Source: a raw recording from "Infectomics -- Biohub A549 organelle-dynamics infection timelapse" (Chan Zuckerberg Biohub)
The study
Live A549 human lung adenocarcinoma cells carrying fluorescent reporters are filmed in 3D over time on Mantis, a combined label-free and light-sheet microscope. With this marker the archive holds 45 fields given dengue virus (five wells) and 9 uninfected fields (one well). Fields of one well can overlap, so they are not independent replicates.

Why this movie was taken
It is one recording of a systematic collection on organelle dynamics during infection, not chosen for what it shows. Dengue virus was given at MOI 5. Left: fluorescence, green = TOMM20 (mitochondria), magenta = pAL40 (viral infection reporter). The record does not explain how pAL40 works; in general, flavivirus sensors of this kind are anchored in the endoplasmic reticulum and move into the nucleus once the viral protease cuts them. Right: label-free phase of the same field, one plane. 67 frames, 30 min apart, 4 to 37 h after infection; 0.227 µm per pixel. Fluorescence is a projection that may miss part of the cells' depth, shown with gamma 0.7 and fixed contrast; the brightest parts can saturate. Bleaching, drift and focus are not corrected.

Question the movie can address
Do the reporter signal, the mitochondria and the cells' shape change over this period, and if so when and in which cells?

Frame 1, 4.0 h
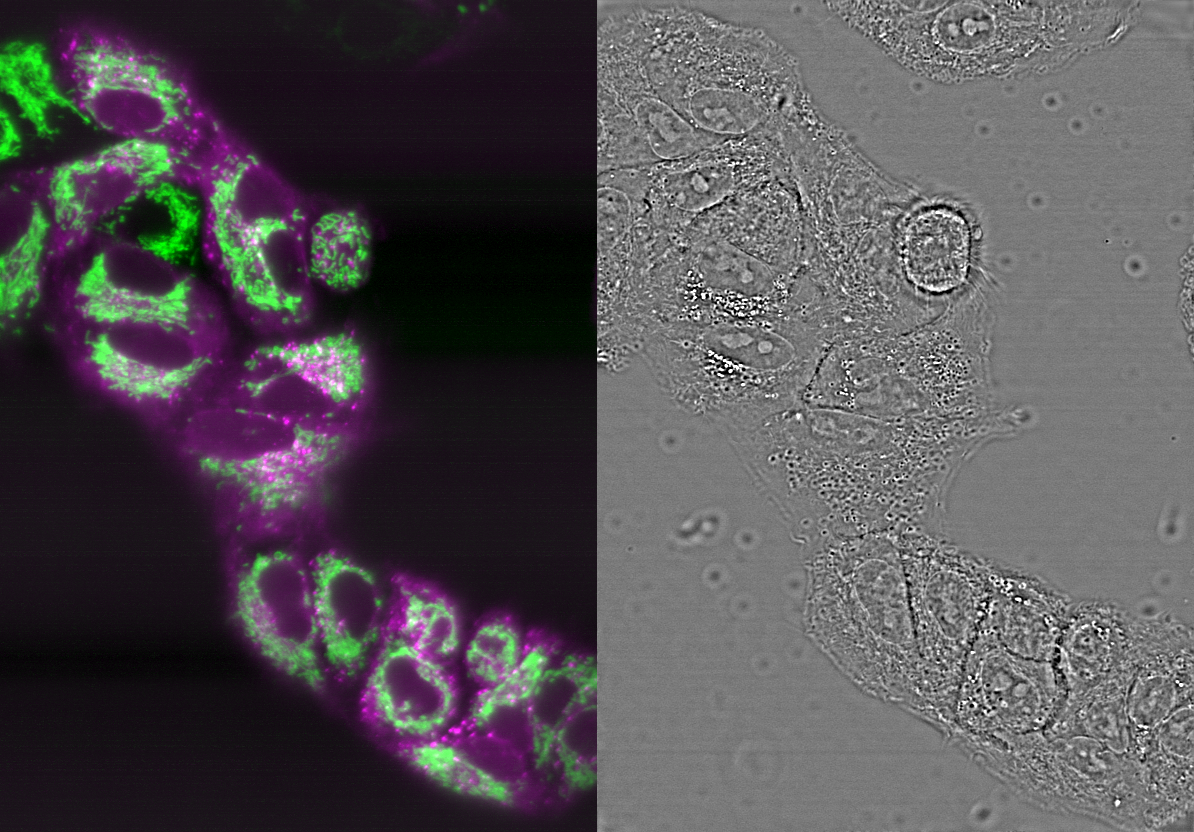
These A549 cells, a lung line with alveolar type II-like features, are growing as a cohesive epithelial strand, and at 4 h they look healthy, with no visible sign yet that dengue virus has taken hold. TOMM20 sits in the mitochondrial outer membrane as part of the protein-import machinery, and it outlines dense threads and short rods packed around or to one side of each nucleus. The flattened cells keep close contacts, smooth oval nuclei and clear nucleoli, and many hold refractile granules, probably lipid droplets or other vesicles.

In other work, dengue enters by endocytosis, is translated at the endoplasmic reticulum and remodels that membrane for replication; its protease NS2B-NS3 also cuts host proteins, including mitofusins. If pAL40 is a sensor of the usual kind, cleavage would send it into the nucleus. Here it is a dim haze with bright puncta among the mitochondria, and no nucleus outshines its cytoplasm, so the sensor appears uncut. The puncta could be reporter aggregates or lysosomes. A few cells show TOMM20 but almost no pAL40, so they could be infected without reporting it.

One cell has rounded up on retraction fibres with mitochondria scattered throughout it, probably in mitosis rather than dying.

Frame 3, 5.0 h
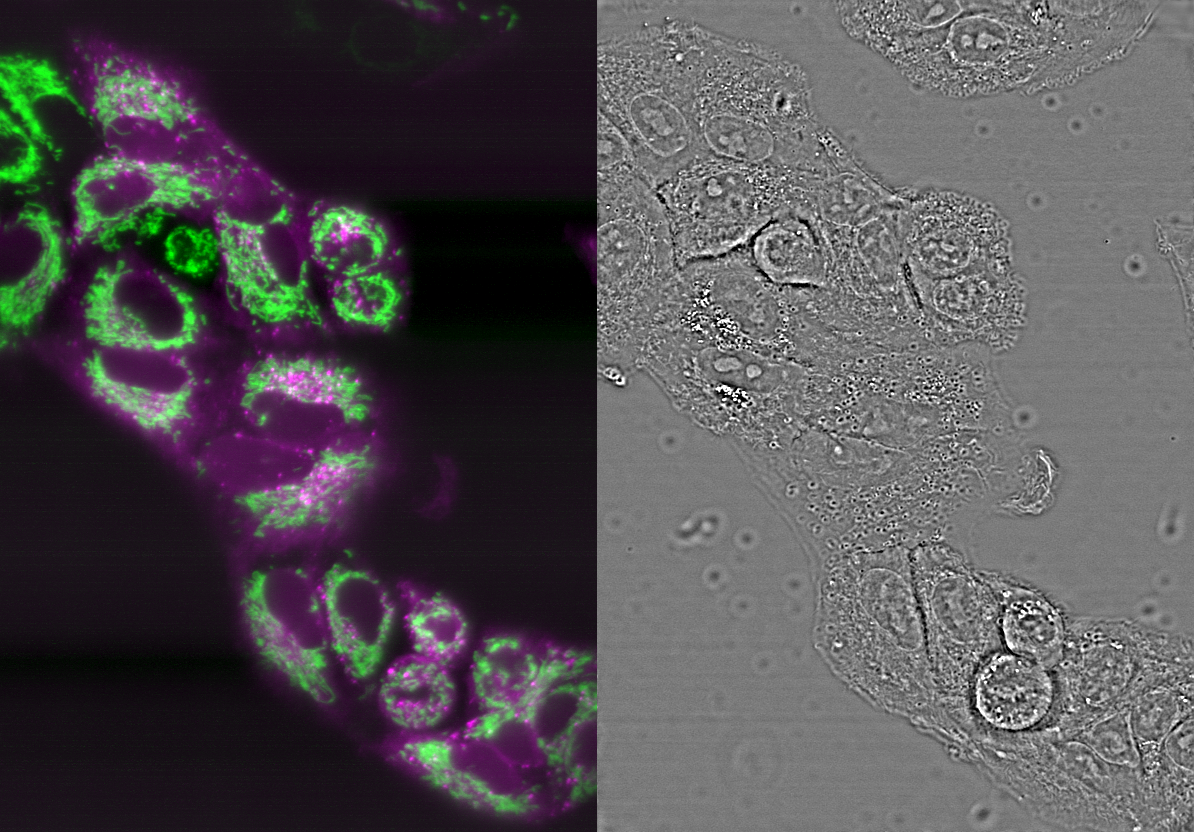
The culture is still proliferating, and most of the shape change this hour looks like cell division rather than viral damage. The rounded cell on retraction fibres was indeed mitotic: by 4.5 h it had split into two daughters, each inheriting a share of the mitochondria, and by 5 h both are flattening again, with nuclei and nucleoli visible. Their pAL40 puncta, scattered before division, regather to one side of each nucleus. That favours organelles drawn toward the centrosome, such as lysosomes, over inert aggregates.

The cell with TOMM20 but little pAL40 also rounded up and blebbed, its mitochondria filling the space where its nucleus had been. It now appears as a small round cell beside a separate patch of mitochondria, probably two daughters. In the lower cluster two neighbours have newly rounded; the larger, with dispersed mitochondria, is probably entering mitosis, while the smaller keeps a nuclear space and is less certain.

In flat cells pAL40 remains unconcentrated in nuclei and the mitochondria stay threadlike, so infection is still not evident.

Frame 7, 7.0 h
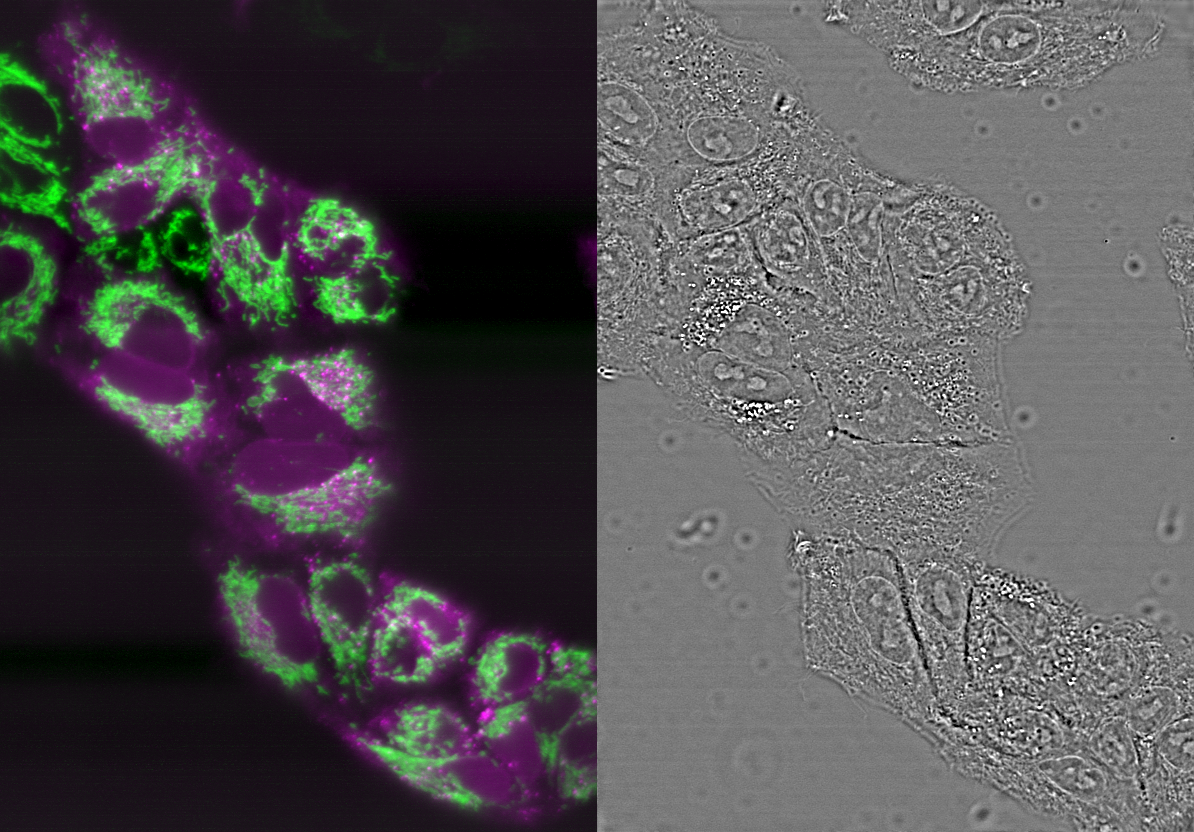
The culture is still dividing, while pAL40 gives a first, uncertain hint of change. In the lower cluster, the larger rounded cell had apparently divided by 5.5 h, since two rounded cells became three. They re-spread over the next 90 minutes, mitochondria ringing dark nuclear spaces. The smaller rounded cell seems to have flattened without dividing. The small TOMM20-bright, pAL40-poor cell and its sister now both have interphase nuclei, confirming that division. The earlier daughters are extending mitochondrial threads outward, as expected when microtubules rebuild after mitosis.

In several flat cells, pAL40 haze now fills the nucleus more distinctly against its surroundings. It rises gradually in one cell left of centre, whose nucleus was dark at 5 h. If the sensor works as usual, this could be early cleavage by viral protease, but overlap with the neighbouring cell, flattening or focus could also contribute. The change is small, and these cells' mitochondria remain threadlike, without obvious damage.

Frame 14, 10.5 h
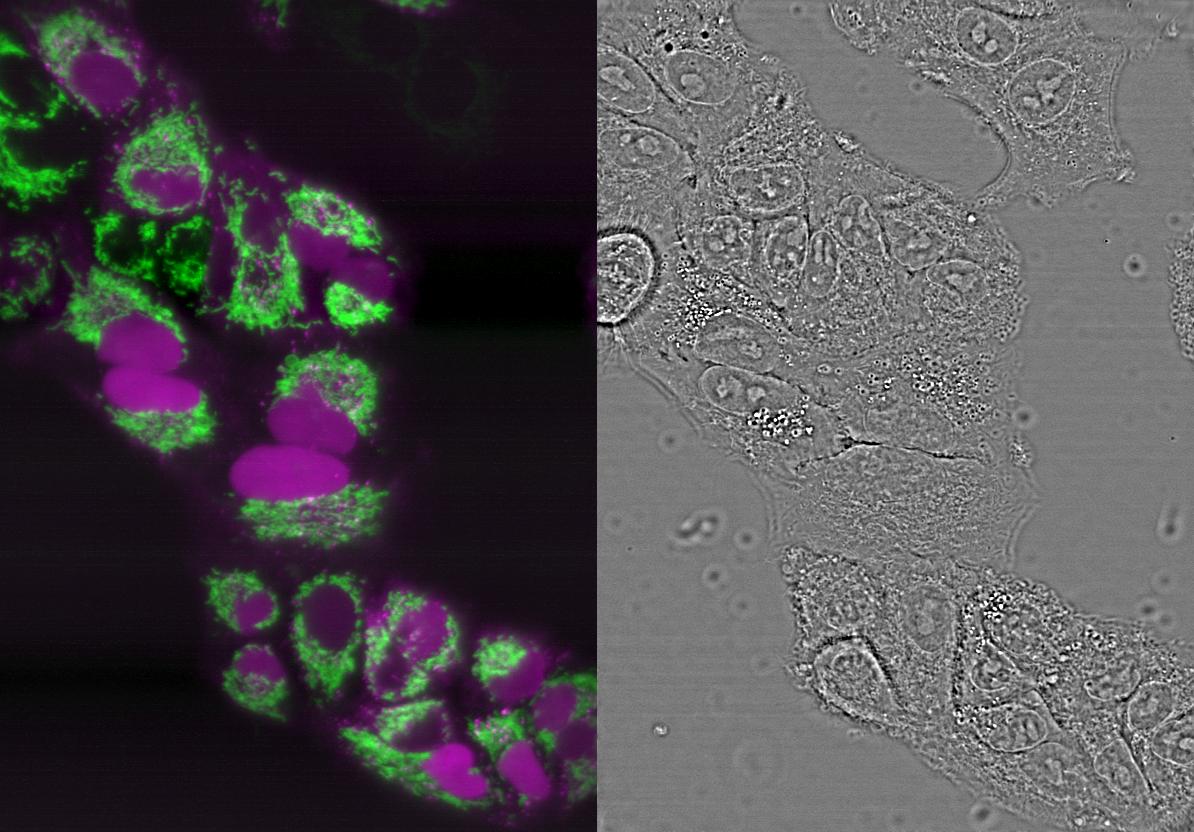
Several cells now appear to carry active viral protease: pAL40 is accumulating in their nuclei while its haze and puncta around the mitochondria thin out, as expected if cleavage frees the sensor from the endoplasmic reticulum. This strengthens the tentative hint at 7 h. The rise is asynchronous. A cell at the bottom of the lower cluster is clearly bright by 9 h, and the two large pairs above it climb steadily through 10.5 h, one nucleus in each pair ahead of its partner. Bleaching cannot brighten nuclei, and the large pairs have not divided, so nuclear envelope breakdown does not explain their signal. Different virus entry times or doses probably set the lag.

The pAL40-poor sisters stay dark, so their infection status remains unknown.

Mitochondria in the bright cells are still threadlike, and their nuclei and contacts look intact, so reporter activation precedes visible damage. Division continues: one cell rounded with a metaphase plate at 10 h and had two daughters by 10.5 h. A newly rounded cell at the strand's edge is probably entering mitosis.

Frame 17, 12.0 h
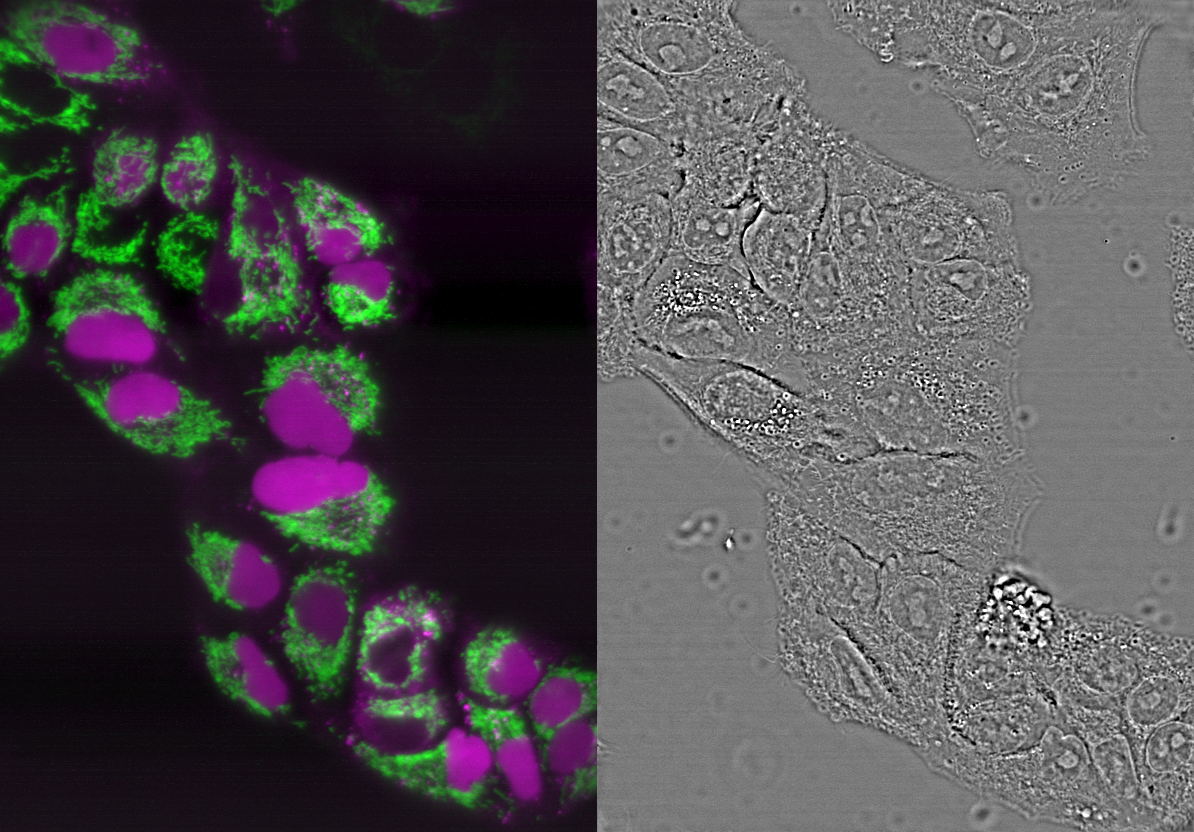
Nuclear pAL40 is spreading to more cells, consistent with viral protease becoming active in them. The sisters from the 10 h division both fill their nuclei with reporter by 12 h, as if they inherited the infection. In the large right-hand pair the lagging nucleus is catching up, while the pAL40-poor sisters stay dark.

Reporter-positive cells can still divide. One in the upper strand had a modestly pAL40-filled nucleus at 11 h, lost that concentration as it rounded by 11.5 h, and was two daughters by 12 h, probably reimporting cleaved reporter as nuclear envelopes re-form. The rounded cell at the strand's edge also divided, by 11 h, and at least one daughter gains nuclear signal.

One granule-rich lower-cluster cell, with modest nuclear pAL40 and bright puncta, collapses between 11.5 and 12 h into a refractile, blebbed mass, and its nucleus is no longer recognizable. This looks like apoptosis, but one death cannot be pinned on dengue. Mitochondria elsewhere stay threadlike, including in the brightest cells.

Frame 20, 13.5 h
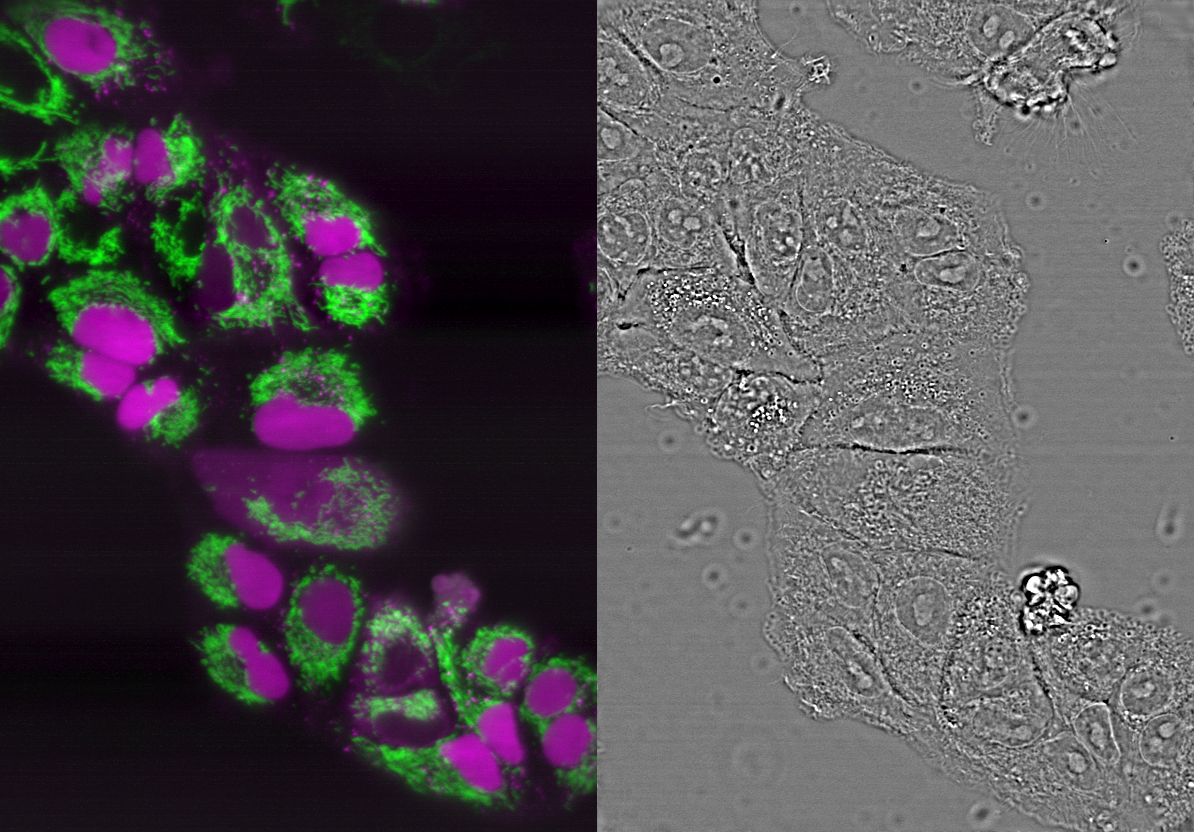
Mitosis in reporter-positive cells is repeatedly releasing and then reconcentrating the nuclear pAL40 pool, so its loss from a nucleus need not mean falling protease activity. In the left-hand large pair, the lower cell rounds and elongates by 12.5 h with pAL40 dispersed and dim. By 13 h it is two daughters with reporter-filled nuclei, and by 13.5 h they are spreading. The upper-strand sisters born at 12 h also concentrate pAL40 stepwise, supporting reimport.

In the right-hand pair, the brightest cell abruptly loses its nuclear boundary between 13 and 13.5 h: pAL40 floods the cytoplasm, mitochondria scatter, and no clear nuclear outline remains in phase. The cell is still flat, so mitotic entry is likely but nuclear rupture remains possible; rounding or division would decide.

In the separate, reporter-poor island, a cell retracts on fibres and becomes two-lobed, probably dividing. The dying cell condenses into refractile bodies retaining diffuse pAL40, strengthening the apoptosis reading. The pAL40-poor sisters stay dark, and interphase mitochondria stay threadlike.

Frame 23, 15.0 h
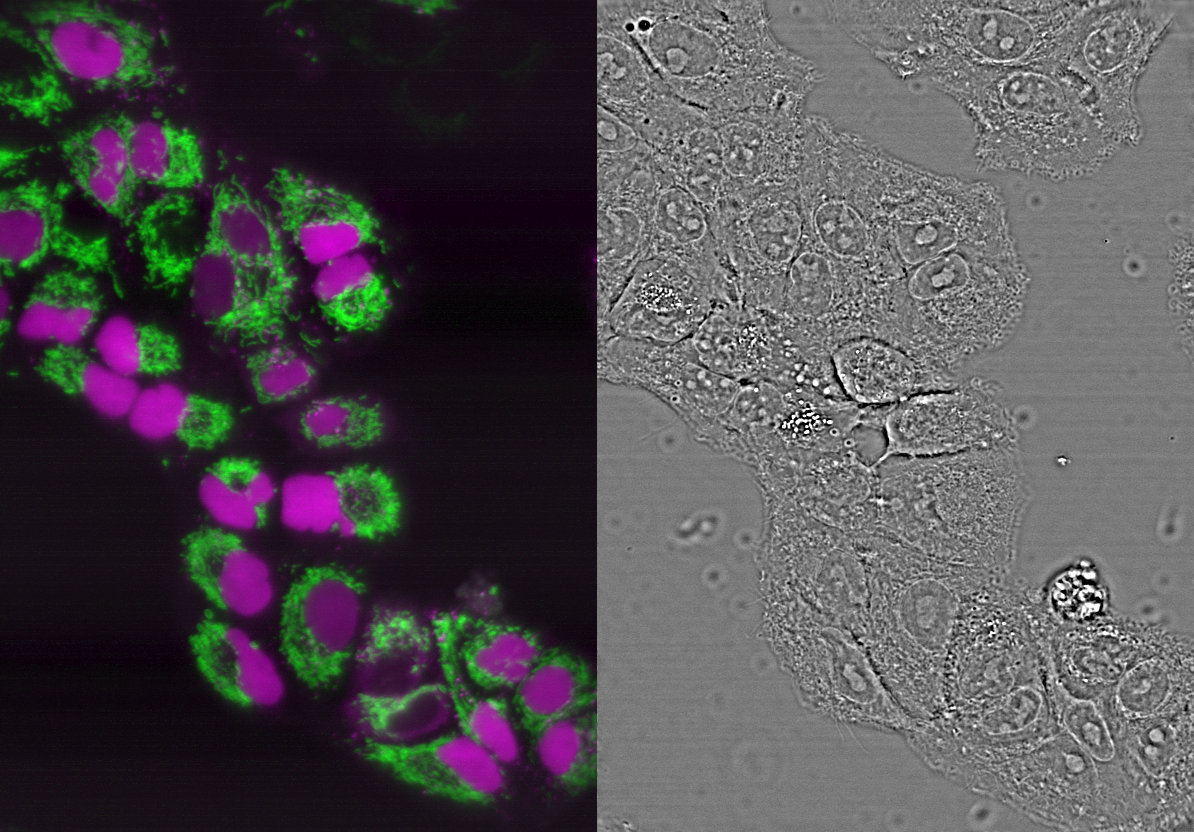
The infected-looking cells complete mitosis despite strong reporter activation, settling the 13.5 h question: the brightest right-hand cell was entering division, not rupturing its nucleus. By 14 h it is two rounded daughters joined by a narrow bridge, and by 14.5 h both nuclei are again full of pAL40. Its partner follows, rounding with dispersed reporter at 14.5 h and forming two daughters by 15 h. The remaining large left-hand cell rounds at 14 h, divides by 14.5 h and has bright daughter nuclei by 15 h. Such fast recovery probably means that already-cleaved reporter is reimported, though new cleavage could add to it. Mitochondria disperse during mitosis, then regroup beside each daughter nucleus as the cells re-spread, without lasting fragmentation.

The reporter-poor island's two-lobed cell also divided. The pAL40-poor sisters remain dark. The apoptotic remnant stays condensed while its pAL40 fades, perhaps through membrane leakage or proteolysis, although movement out of the imaged depth could contribute.

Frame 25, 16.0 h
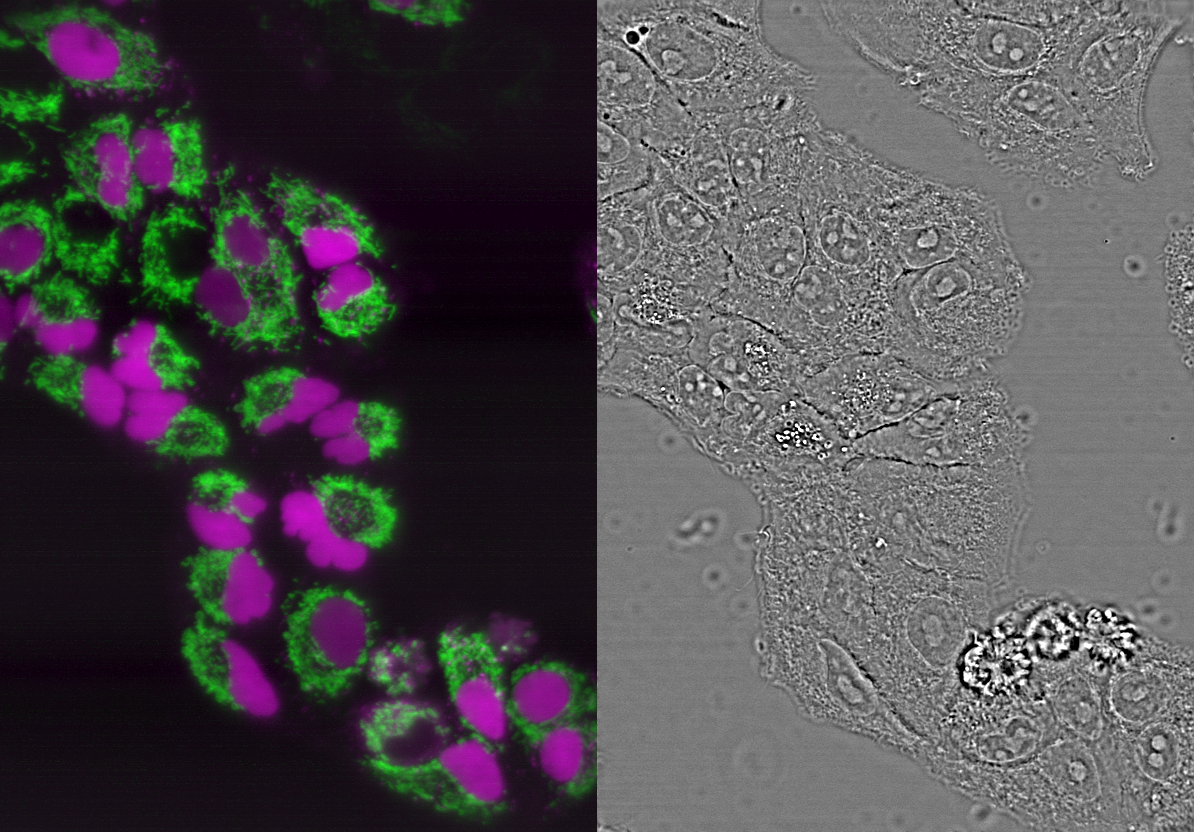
Cell death is now spreading locally in the lower cluster: two more cells collapse next to the first apoptotic remnant. At 15 h both were flat. By 15.5 h one has become a granular, refractile mass and the other is throwing out large blebs, and by 16 h both are condensed and TOMM20 has gone from threads to clumps. This speed and blebbing fit apoptosis. One had a reporter-filled nucleus, but the other kept puncta and a mostly dark nucleus, so death does not simply follow reporter activation. Shared infection, toxic signals from neighbours or a stress unrelated to virus could all contribute.

The last right-hand daughters refill their nuclei with pAL40 by 15.5 h and flatten, again fitting reimport. Several bright nuclei are lobed or indented around compact mitochondrial masses. In Zika infection, replication membranes gather in large clusters beside the nucleus [PMC10754076], and a similar mass might dent it here, but recent mitosis is an alternative. The pAL40-poor sisters in the upper strand stay dark.

